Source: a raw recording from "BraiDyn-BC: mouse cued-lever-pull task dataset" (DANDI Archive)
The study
Mice were imaged across the dorsal cortex over 15 sessions while water-restricted and head-fixed, learning to pull a lever with the right forelimb within 1 s of a tone for water. Rest and sensory-stimulation recordings were also made.

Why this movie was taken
It is one recording of many, not chosen for its content; the collection links cortical activity to movement and learning. Male VGluT1-Cre::Ai162 mouse, 213 days old, awake, training day 12. Excitatory neurons express the calcium indicator GCaMP6s, imaged through intact skull; the signal is population activity, not single cells. Left panel: blue-excited fluorescence, fixed contrast. Right panel: blue minus violet dF/F (brighter = more active; -6.2% black to +27.1% white) against each pixel's 25th percentile in this clip; some blood-flow signal may remain on vessels. Olfactory bulbs top, visual cortex bottom, left hemisphere left. Clip 0-59.4 s, 199 frames, about 0.3 s each (9 raw frames averaged); faster events are blurred. Scale not recorded. Tone and successful pull at 3.9 s, water at 4.1 s; lever-pull bouts from 4.0 s, recurring until the end, longest 39.5-47.0 s; brief licking in many bouts. Load-sensor body movement varies, highest in the last 2 s.

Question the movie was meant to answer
How does activity across the dorsal cortex relate in time and place to the tone, water, lever pulls, licking and body movement?

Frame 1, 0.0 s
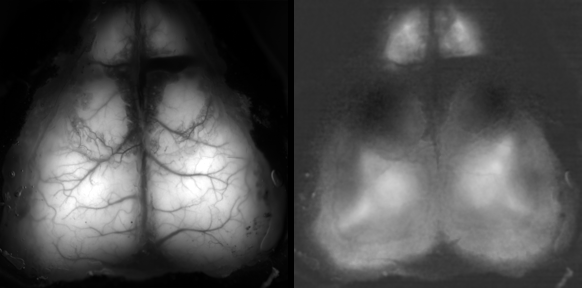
The dorsal cortex filmed here is a bilateral sheet of sensory, motor and association areas, with the olfactory bulbs in front. Its excitatory neurons carry GCaMP6s, which brightens when spikes and synaptic input raise calcium. The sensor decays over roughly a second, so each frame sums recent population activity. In other work, frontal and motor areas help prepare and drive forelimb and tongue movements, while somatosensory areas receive touch and limb feedback. The left hemisphere mainly controls the right forelimb, so tone, pull and reward may recruit the two sides differently.

Before the tone and the first detected pull, the brain is already active and regionally organised. Calcium is high in matching medial parietal territories of both hemispheres, probably hindlimb and trunk somatosensory cortex, with arms reaching toward forelimb cortex in front and along the back of the barrel field. The barrel fields are dimmer, posterior visual cortex is intermediate, and the anterolateral frontal and motor areas are lowest. This symmetry suggests shared input, perhaps from posture or small body movements, though one frame cannot show the cause. The bulbs are also bright, possibly through sniffing-related input. Each pixel is compared with its own low level, so these are relative states, and residual haemodynamics may contribute.

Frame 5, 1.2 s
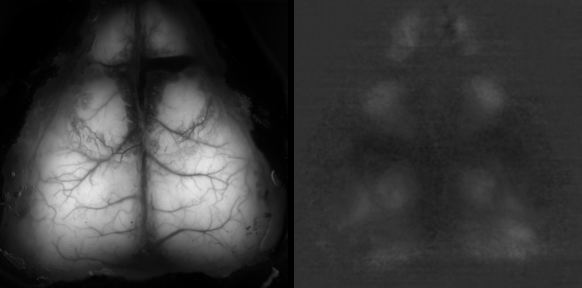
The posterior cortex is leaving its active state while lateral frontal cortex briefly turns on, all well before the tone at 3.9 s, so this is spontaneous or movement-related activity rather than a response to the cue. Medial parietal calcium holds until about 0.3 s, then falls in both hemispheres together to near each pixel's low level by 1.2 s. That pace is close to GCaMP6s decay, so the neurons probably cut their firing sharply, perhaps because a shared thalamic or neuromodulatory drive, or limb and trunk feedback, ended.

The frontal areas first dip further, at 0.6 s. By 0.9 s a band along their lateral edge has brightened on both sides, more strongly on the right, and by 1.2 s it has become a compact anterolateral focus. This could be orofacial or premotor activity, or a spontaneous wave shifting medially; nothing here decides between them. A faint posterolateral visual patch outlasts the decline on the right. The bulbs fade mostly after 0.9 s, later than parietal cortex, suggesting a partly separate drive.

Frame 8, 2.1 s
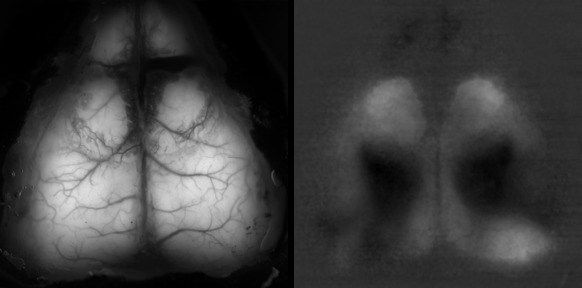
The cortex switches abruptly, before any tone, into a pattern that sets frontal and midline areas against limb somatosensory cortex. At 1.5 s the anterolateral frontal foci have faded and the lateral forelimb/anterior barrel region has dropped sharply on both sides. Within the next 0.3 s excitatory neurons across both frontal motor areas become active, together with the midline strip, probably retrosplenial and cingulate cortex. The earlier frontal focus was therefore a separate, brief event, not a wave that simply spread medially.

By 2.1 s frontal calcium is sustained and midline calcium is easing, while the dark territory has deepened and moved back over medial limb/trunk cortex. Body movement is low here, so limb cortex may simply be losing limb and trunk feedback while frontal cortex becomes active; mutual suppression between the networks is a guess. Firing there has probably fallen, although blood-volume changes following the earlier activity could add to the dip. Visual cortex brightens strongly only on the right, suggesting one-sided visual drive or a local spontaneous event. The bulbs fall below baseline.

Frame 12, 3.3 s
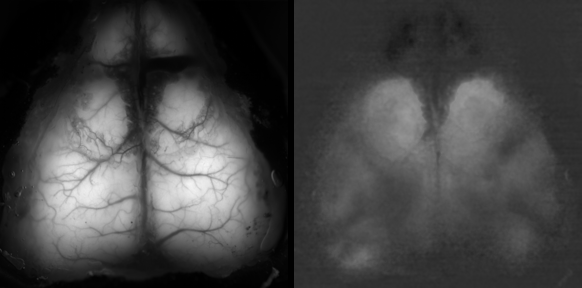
Before the tone, excitatory activity consolidates across both frontal and motor cortices while the opposition to limb somatosensory cortex relaxes. The frontal signal dips at 2.4 s, then by 3.0 s strengthens and fills a broad territory reaching back through motor cortex. It is nearly symmetric, so it is not specific to the trained right forelimb. It may reflect arousal, posture or licking-related preparation, though cue anticipation cannot be excluded.

Limb/trunk cortex recovers most of its deep dip within 0.3 s, faster than blood volume usually changes, which favours resumed firing as the main cause. The lateral whisker and face fields then rise on both sides. Retrosplenial cortex falls to a low at 3.0 s while frontal cortex stays high, so their earlier coactivation was transient.

The right visual patch decays as a left one builds to about 3.0 s, arguing for separate, offset drives. The bulbs stay low. Sharp vessel-aligned edges of the frontal signal suggest some residual haemodynamics.

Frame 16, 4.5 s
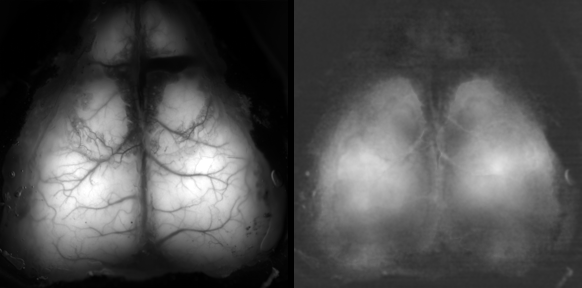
Around the tone, pull and water, the cortex shifts from frontal dominance to strong activity in somatosensory cortex on both sides. The tone did not start this: the whisker/face fields and the limb fields had both been climbing since about 2.4 s and were 5-8% above baseline by 3.6 s, while body movement was still low, so whisking or movement preparation could explain the early part. The steep part comes at 4.2 s, with the pull at 4.0 s and lick contacts from 4.1 s: medial limb calcium nearly doubles within 0.3 s, and by 4.5 s activity peaks near the forelimb/anterior barrel border. Touch and limb feedback from pulling, licking and posture probably converge there. The two sides are almost equally strong (about 21% left, 23% right), so feedback from the right forelimb alone cannot explain it.

Medial frontal motor patches dim by 4.5 s while lateral frontal cortex stays active, suggesting that the earlier broad frontal drive is being reshaped. Posterior visual and retrosplenial cortex dips to about 3.9 s, then partly recovers. The bulbs step only just above baseline at 4.2 s, perhaps through sniffing; midline vessels brighten faintly in the same frames, so residual haemodynamics may contribute.

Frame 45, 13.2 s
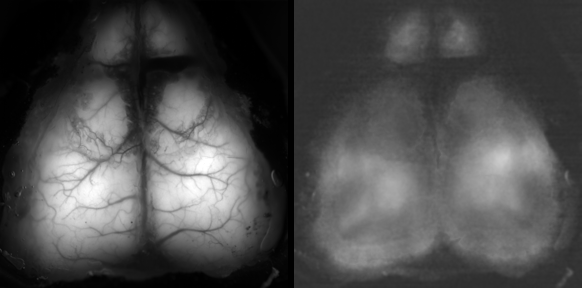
The cortex goes through two more rounds of limb activity with no tone or water, but each time with pulling and licking. Limb cortex stays active through the first pull bout, with a second forelimb peak at 6.0-6.3 s, and reaches a low by 7.8 s, after pulling stops at 6.5 s. It rises again from 8.4 s as pulls (8.0-9.3 s) and licks (8.3-8.7 s) resume, and the bulbs and posterior visual cortex join by 9.3 s. Cue and reward are therefore not needed, while movement and its feedback probably pace the sequence.

Frontal motor cortex falls silent first, by 9.9 s. Parietal activity then collapses, leaving limb somatosensory cortex at its lowest at 11.4 s, while a left visual patch persists. Frontal and barrel neurons are active by 11.7 s, about half a second before the next pull, and retrosplenial cortex joins at 12.0 s. As that pull begins at 12.3 s, frontal cortex fires a large bilateral burst, about 22% anterolaterally, with the lateral face and barrel band. Licks follow at 12.5 s, and activity passes to somatosensory cortex by 13.2 s, with the forelimb/anterior barrel focus stronger on the right.

The visual patch has switched sides, so its drive is partly separate.

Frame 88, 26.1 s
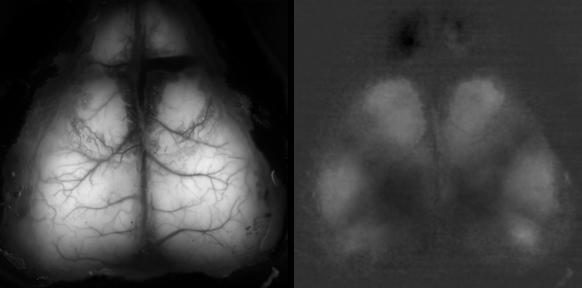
Two more bouts of pulling and licking each carry the cortex into a long somatosensory state. After a deep, widespread low at 14.7-15.9 s, with only weak anterolateral frontal activity left, limb and forelimb cortex rise steeply from 16.5 s, just after pulls begin at 16.3 s and licks at 16.4 s. By 17.7 s the right forelimb/anterior barrel border reaches about 27%, its strongest activity so far, and it fades within about a second of the last pull at 18.4 s. Frontal cortex then leads: it is active from 20.4 s, before the next pull at 21.2 s, while limb cortex is at a low.

Limb cortex stays above 10% for about 3 s, peaking near 24.0 s around dim barrel fields. That plateau outlasts a single spike burst seen through GCaMP6s, and it outlasts the licks (to 22.0 s) but not the pulls (to 24.1 s), so limb feedback probably sustains it. Most of the limb signal is gone by 24.9 s, while the lateral frontal edges and visual cortex fade later. After a low at 25.5 s that spares posterior visual cortex, both frontal motor areas and both barrel fields switch on by 26.1 s, with limb cortex near baseline; renewed whisking could drive this pairing. The midline strip barely joins, and the visual patch again favours the right.

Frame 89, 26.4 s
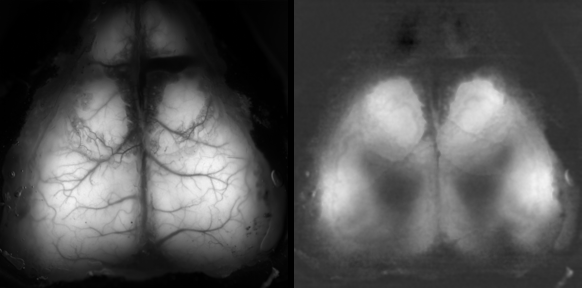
Excitatory neurons across the frontal motor areas and barrel fields now fire in a strong, nearly synchronous bilateral burst, just as a new pull bout begins at 26.4 s. The activity that was starting at 26.1 s becomes a calcium rise of about 20% within 0.3 s. That is faster than blood volume usually changes, so neural calcium probably dominates. A lateral band now joins frontal cortex to the whisker/face fields on each side. The pattern was already building in the frame before, so preparation for the pull could start it; whisker and face movement, with motor and sensory cortex exciting each other, or an arousal-linked input could recruit the rest.

Retrosplenial and midline cortex also switches on, following frontal and barrel cortex by roughly one frame. Medial limb/trunk cortex stays as two dim islands, rising only to about 3%, perhaps from scattered light. The exclusion is therefore local, not a cortex-wide lag, and limb cortex is not simply driven by the pull onset. The right visual patch no longer stands out, and the bulbs stay low, so neither shares in the burst.

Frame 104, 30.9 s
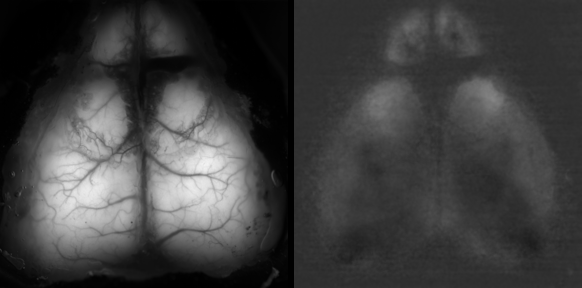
The burst hands over from frontal/barrel cortex to limb cortex, then dies away, and a weaker frontal phase begins. By 27.0 s frontal calcium has dropped sharply while limb/trunk and visual cortex rise, following the first lick contacts at 26.6 s. The limb exclusion at 26.4 s was therefore a brief delay. By 27.9 s frontal cortex is below baseline and only medial limb/trunk cortex stays strongly active, more on the left. Frontal firing probably stopped abruptly, though delayed blood-volume changes could deepen the dip. Licking has ended by 27.1 s but pulling continues to 28.8 s, so limb feedback could sustain the parietal phase, with right-limb input favouring the left side.

Limb calcium fades by 29.4 s, soon after pulling stops, as the bulbs peak. The bulbs thus lag this limb phase by about 2 s and are not simply following cortex; sniffing is a plausible drive. At 30.0 s frontal and somatosensory cortex reach a broad bilateral low, sparing posterior visual/retrosplenial cortex. By 30.9 s both frontal motor areas are active again, stronger anterolaterally on the right, with only faint lateral cortex and bulbs still raised. Barrel recruitment thus varies between frontal phases.

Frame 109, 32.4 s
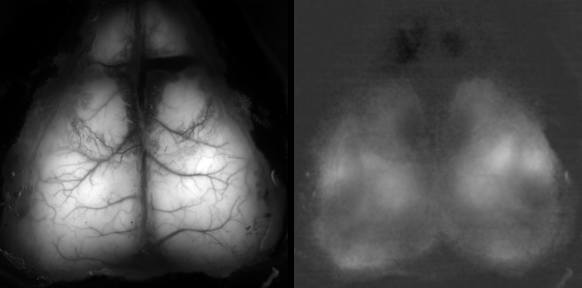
The cortex completes another handover from frontal to somatosensory activity, this time apparently passing back through motor cortex. From 31.2 to 31.5 s, before the next pull and with very little body movement, frontal excitatory activity persists and shifts backward and medially, while the whisker/face fields switch on, left first. Barrel recruitment was therefore delayed in this phase, not nearly absent as I implied at 30.9 s. Limb/trunk cortex falls to its low at 31.2 s, deepest on the right.

By 31.8 s, as pulling starts, that low has largely lifted, and weak activity links motor cortex to forelimb cortex. Somatosensory firing then builds over about 0.6 s, with lick contacts from 31.9 s, into paired limb/trunk foci, plus a stronger right forelimb/anterior barrel focus (17% versus 11% on the left) and lateral face activity, while medial frontal cortex dims. Limb and face feedback probably drives much of this, though motor-to-sensory excitation or shared thalamic input could produce the same order. The right-sided focus again argues against right-forelimb feedback alone.

Visual cortex brightens along its left posterior edge first, from 31.5 s, and on both sides by 32.4 s. The bulbs drop below baseline within 0.3 s, abruptly enough for GCaMP6s that haemodynamics may contribute.

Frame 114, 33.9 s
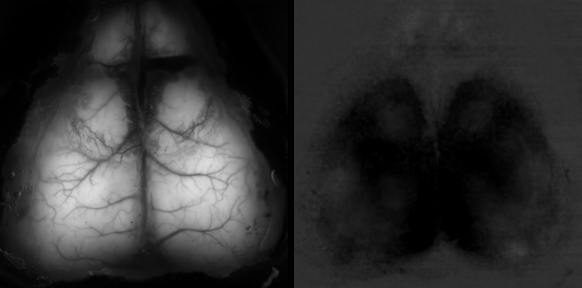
The cortex shuts down from front to back into a widespread low, with calcium falling in both hemispheres together, as the short pull bout ends at 32.4 s. Frontal motor cortex loses its remaining activity by 33.0 s and is below baseline by 33.3 s. The right forelimb/anterior barrel focus fades next, while the paired limb/trunk foci outlast it and have sunk below baseline by 33.6 s. Firing probably collapsed widely once movement and its feedback stopped, leaving mostly GCaMP6s decay; a withdrawal of arousal or thalamic drive could do the same. Blood volume lagging the earlier activity could deepen the trough.

Unlike the low at 30.0 s, this one includes retrosplenial and most visual cortex, with the posterior midline becoming among the darkest areas, so posterior cortex is not always spared. Medial frontal cortex and the barrel fields are already slightly less suppressed by 33.9 s, possibly the start of another frontal phase.

The bulbs jump up at 32.7 s, stay active through 33.3 s as cortex declines, then fade. They therefore trail the somatosensory peak by about half a second, perhaps through sniffing around the bout.

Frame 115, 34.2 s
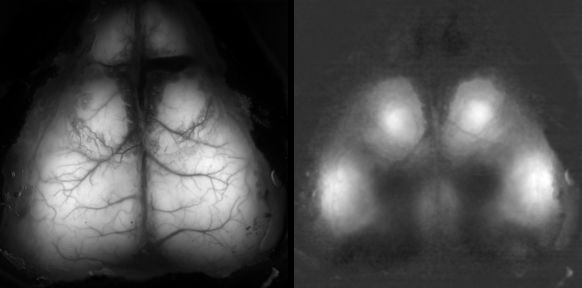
Excitatory neurons in both frontal motor cortices and both barrel fields fire in a large, nearly synchronous burst, taking the cortex from its widespread low to one of the strongest patterns so far within about 0.3 s. A brief pull (34.1-34.4 s) begins with it, and no lick is detected. These same territories were already slightly less suppressed at 33.9 s, so the burst may have begun just before the pull. Frames this far apart cannot show which area leads.

The pattern closely repeats 26.4 s, which also coincided with a pull onset after a low. A motor command with whisker and face movement, motor and whisker cortex exciting each other, is therefore plausible; a shared thalamic or arousal-linked release of rested circuits could contribute. The near symmetry argues against right-forelimb control alone.

Retrosplenial cortex rises about half as far in the same frame, with no resolvable lag this time. Limb/trunk cortex only returns to about baseline, so a pull onset without licking does not engage it, while posterior visual cortex stays low and the bulbs remain near baseline. Recruitment remains selective.

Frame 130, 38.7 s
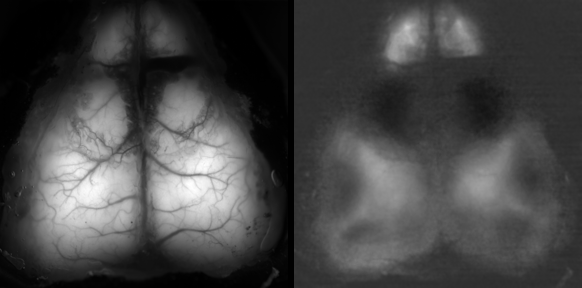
The cortex fires a second frontal and barrel burst before any handover to limb cortex, and the handover comes only when licking resumes. By 34.8 s the first burst is almost gone. That is fast for GCaMP6s decay, so firing was probably brief. Visual cortex, more on the left, then brightens above a limb low to 35.4 s. At 36.0 s, just after another short pull at 35.8 s without licking, frontal and barrel neurons burst again, reaching about 16%, with retrosplenial cortex joining. Limb cortex stays below baseline, so a pull onset alone again fails to engage it.

At 36.6 s mainly frontal activity remains, while limb and posterolateral visual cortex are strongly suppressed. The limb low lifts by 37.2 s, as pulling starts at 37.1 s, with weak activity extending back through motor cortex. Licks follow at 37.3 s, and somatosensory cortex is strongly active by 37.8 s, again focused on the right forelimb/anterior barrel border.

By 38.7 s, just after pulling stops at 38.4 s, frontal cortex is below baseline and limb cortex stays active around dim barrel fields, as near 24.0 s. Feedback from this pull and lick bout is the likeliest drive. The left bulb rises alone at 34.8 and 36.9 s, then both peak with limb cortex at 38.4 s, perhaps through sniffing.

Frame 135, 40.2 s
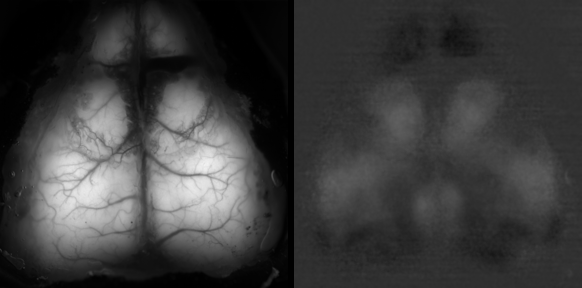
The cortex collapses into a widespread low, then restarts from the midline as the longest pull bout begins. Limb/trunk calcium fades over about 0.6 s while frontal cortex sinks to its trough at 39.3 s. The bulbs outlast most of this decline, then fall below baseline by 40.2 s.

At 39.6 s excitatory neurons in retrosplenial cortex fire together in both hemispheres. Medial frontal cortex recovers sharply alongside them, but lateral and posterolateral visual cortex stay suppressed. Retrosplenial calcium then declines as weak forelimb/anterior barrel activity appears, and by 40.2 s both frontal motor areas and barrel fields are moderately active around dim limb cortex. Retrosplenial cortex can therefore lead this pairing, unlike at 26.4 s, where I described it as following.

The pull starts around 39.5 s, so a movement or arousal-linked signal could recruit the midline network, with whisking or pulling later engaging sensorimotor cortex. However, a spontaneous network transition fits too, and the frames are too coarse to separate cause from consequence.

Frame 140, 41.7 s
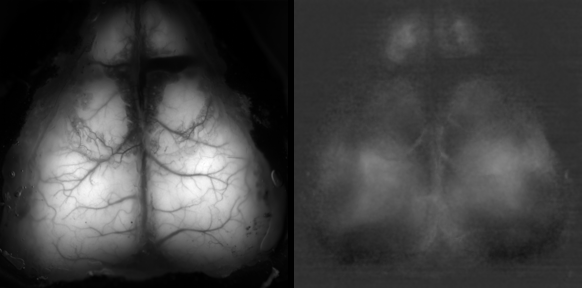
Excitatory neurons in frontal motor, barrel and retrosplenial cortex fire in a strong bilateral burst at 40.5 s, then the cortex passes through a low into somatosensory activity, all within the longest pull bout. Pulling therefore does not hold the cortex in one state. For its first 2 s the bout runs without licking and limb/trunk cortex stays within a few percent of baseline; it rises only at 41.7 s, with lick contacts from 41.6 s. Licking, or the posture and body movement that go with it, is thus a better candidate than pulling alone for engaging limb cortex.

Retrosplenial cortex reaches 15-18%, joining the burst more strongly than at 34.2 s and with no resolvable lag, so its 39.6 s activity may have been a separate event rather than the lead I suggested. Limb/trunk cortex stays excluded as dim islands. Most of the signal is gone by 41.1 s, retrosplenial cortex fading last, while posterolateral visual cortex sinks to its trough at 41.4 s.

By 41.7 s limb and forelimb/anterior barrel cortex are active on both sides. The bulbs rise modestly from 40.8 s as cortex declines, perhaps through sniffing. Midline vessels brighten from 41.4 s, so residual haemodynamics probably contribute there.

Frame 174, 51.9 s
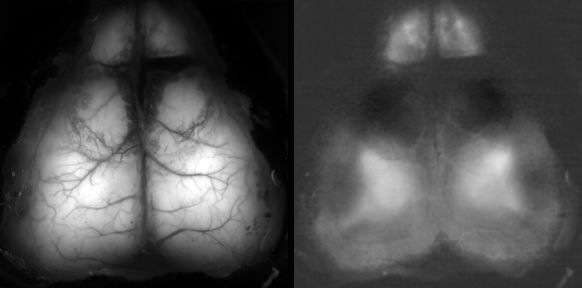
The cortex follows three bouts of licking and pulling, separated by deep lows, two of them inside the longest pull bout. Limb cortex peaks at 42.3 s after the licks at 41.6 s, then sinks into one of the deepest lows of the movie at 44.7 s although the pull bout is still logged. With licks from 45.3 s it climbs again to about 21% at 46.5 s, the right forelimb/anterior barrel border reaching 25%. Pulling ends at 47.0 s, and the limb state collapses by 48.0 s.

Frontal excitatory neurons restart faintly on both sides at 48.6 s, and by 48.9 s frontal cortex and the barrel fields are clearly active together, though the mouse barely moves. They weaken at 49.5 s and then burst at 50.1 s as the next pull begins. Frontal activity therefore precedes the pull by more than a second and may prepare it, recruiting barrel cortex; shared thalamic input remains possible. Retrosplenial cortex stays low through this burst, so its participation at 26.4 and 40.5 s was optional.

By 50.7 s, after licks at 50.4 s, activity spans motor and somatosensory cortex. Limb cortex is strongly active from 51.3 to 51.9 s, while frontal cortex returns to or below baseline. The bulbs rise alongside limb cortex, perhaps through sniffing. A right visual patch persists to 49.5 s while the left is mostly suppressed, again suggesting separate drives.

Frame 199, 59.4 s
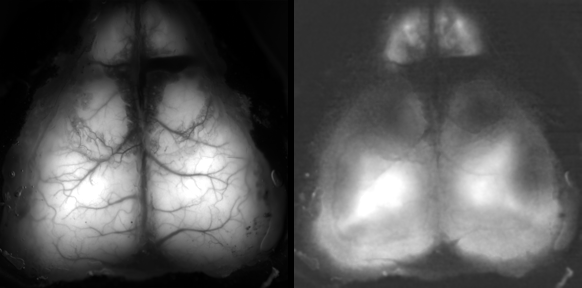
The last limb state does not collapse. The state of 51.9 s ends first, gone by 54.0 s after pulling stops at 52.7 s, and the usual handover follows: anterolateral frontal cortex is active from 54.3 s around a limb low, activity spreads broadly by 55.5 s, as pulls (55.2 s) and licks (55.5 s) begin, and limb cortex takes over by 56.7 s. Pulling then continues to the end, licking stops at 55.9 s, and body movement climbs to the clip's highest.

From 57.6 s the peak moves from the right forelimb/anterior barrel border to the paired medial limb/trunk fields, which reach 24-26%, their strongest and longest activity in the clip; the forelimb border itself was stronger near 17.7 s. The left field saturates the display and extends behind the barrel field, while the barrel fields stay relatively dim. Trunk and hindlimb feedback, with arousal, probably sustains firing; the left bias could reflect more right-sided limb or body input. The state began with the pull and lick bout, before the strongest movement, so movement prolongs and deepens it rather than being its only trigger.

Posterior visual cortex also brightens, as expected if arousal rises. Medial frontal cortex partly recovers beside the lateral frontal low, perhaps as body-related motor areas engage. Slow blood-volume changes may contribute. The bulbs dip at 58.8 s, then rebound, briefly out of step with limb cortex.

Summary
Excitatory neurons across the dorsal cortex move as a bilateral network through a recurring order: frontal activity, variable barrel and retrosplenial recruitment, limb somatosensory activity, then a widespread low. Clear examples run from 2.1 to 4.5 s, 30.9 to 33.9 s and 48.6 to 51.9 s. Frontal activity tends to lead limb activity by about 1.5 s, but only moderately (r about 0.5).

The order is paced by behaviour. Medial limb cortex rises to half height within about 0.4 s of all 12 lick onsets, each in a pull bout, and falls to half about 0.6-1.2 s after pulling stops. Six large frontal bursts, most with barrel cortex, occur at 12.3, 26.4, 34.2, 36.0, 40.5 and 50.1 s; five start with a pull onset while limb cortex is still near baseline. The final limb phase is the strongest and longest in medial limb/trunk cortex, while the right forelimb border was stronger near 17.7 and 46.2 s. Movement feedback, motor preparation and arousal could together shape the cycle. Slow haemodynamics may exaggerate the lows.

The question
The movie answers much of it. Limb activity follows body movement closely (r about 0.9 in 2 s bins; frontal cortex about 0.1), and does so in four other recordings, including a rest recording of this mouse without pulls or licks. Body movement is therefore enough to engage limb cortex. Limb phases follow licking within pull bouts, whereas the large frontal/barrel bursts mark pull onsets. Frontal cortex is often active before a pull (2.7-3.9, 11.7-12.0, 30.9-31.5, 48.9-49.8 s), consistent with preparation; in other work cortex-wide activity predicts self-initiated lever pulls seconds ahead (PMC9671502). The tone and water add nothing that this single trial can separate, because the 4.5 s rise had begun by 3.6 s and resembles uncued bouts. Licking, pulling and posture overlap, so their shares and any causal direction remain open. Aligning many trials is needed.

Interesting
1. Pulls without licks do not engage limb cortex. At 34.1 and 35.8 s, and for the first 2 s of the bout from 39.5 s, frontal and barrel cortex burst but limb cortex stays near or below baseline; it rises once licks begin at 37.3 and 41.6 s. Perhaps these pulls are small, or licking comes with a whole-body posture change. Confidence is moderate, with three cases. Film paws and tongue, and compare licked and unlicked pulls.

2. The forelimb/anterior barrel focus is usually stronger on the right, ipsilateral to the trained limb. The same bias appears in this mouse four sessions earlier and at rest before lever training, but not in two other mice. It is therefore probably a feature of this animal, its posture or the optical window, not of the task. Compare more mice and paw videos.

3. The olfactory bulbs mostly follow limb cortex, about 0.3 s later (r about 0.7), and 0.3-0.6 s later in the other recordings. Exceptions are a peak about 2 s late at 29.4 s and a mainly left-sided rise at 34.8 s. Faster sniffing with movement is plausible, but respiration was not recorded and haemodynamics could contribute. In-plane motion is negligible. Record respiration, and test whether blocking airflow removes the signal.

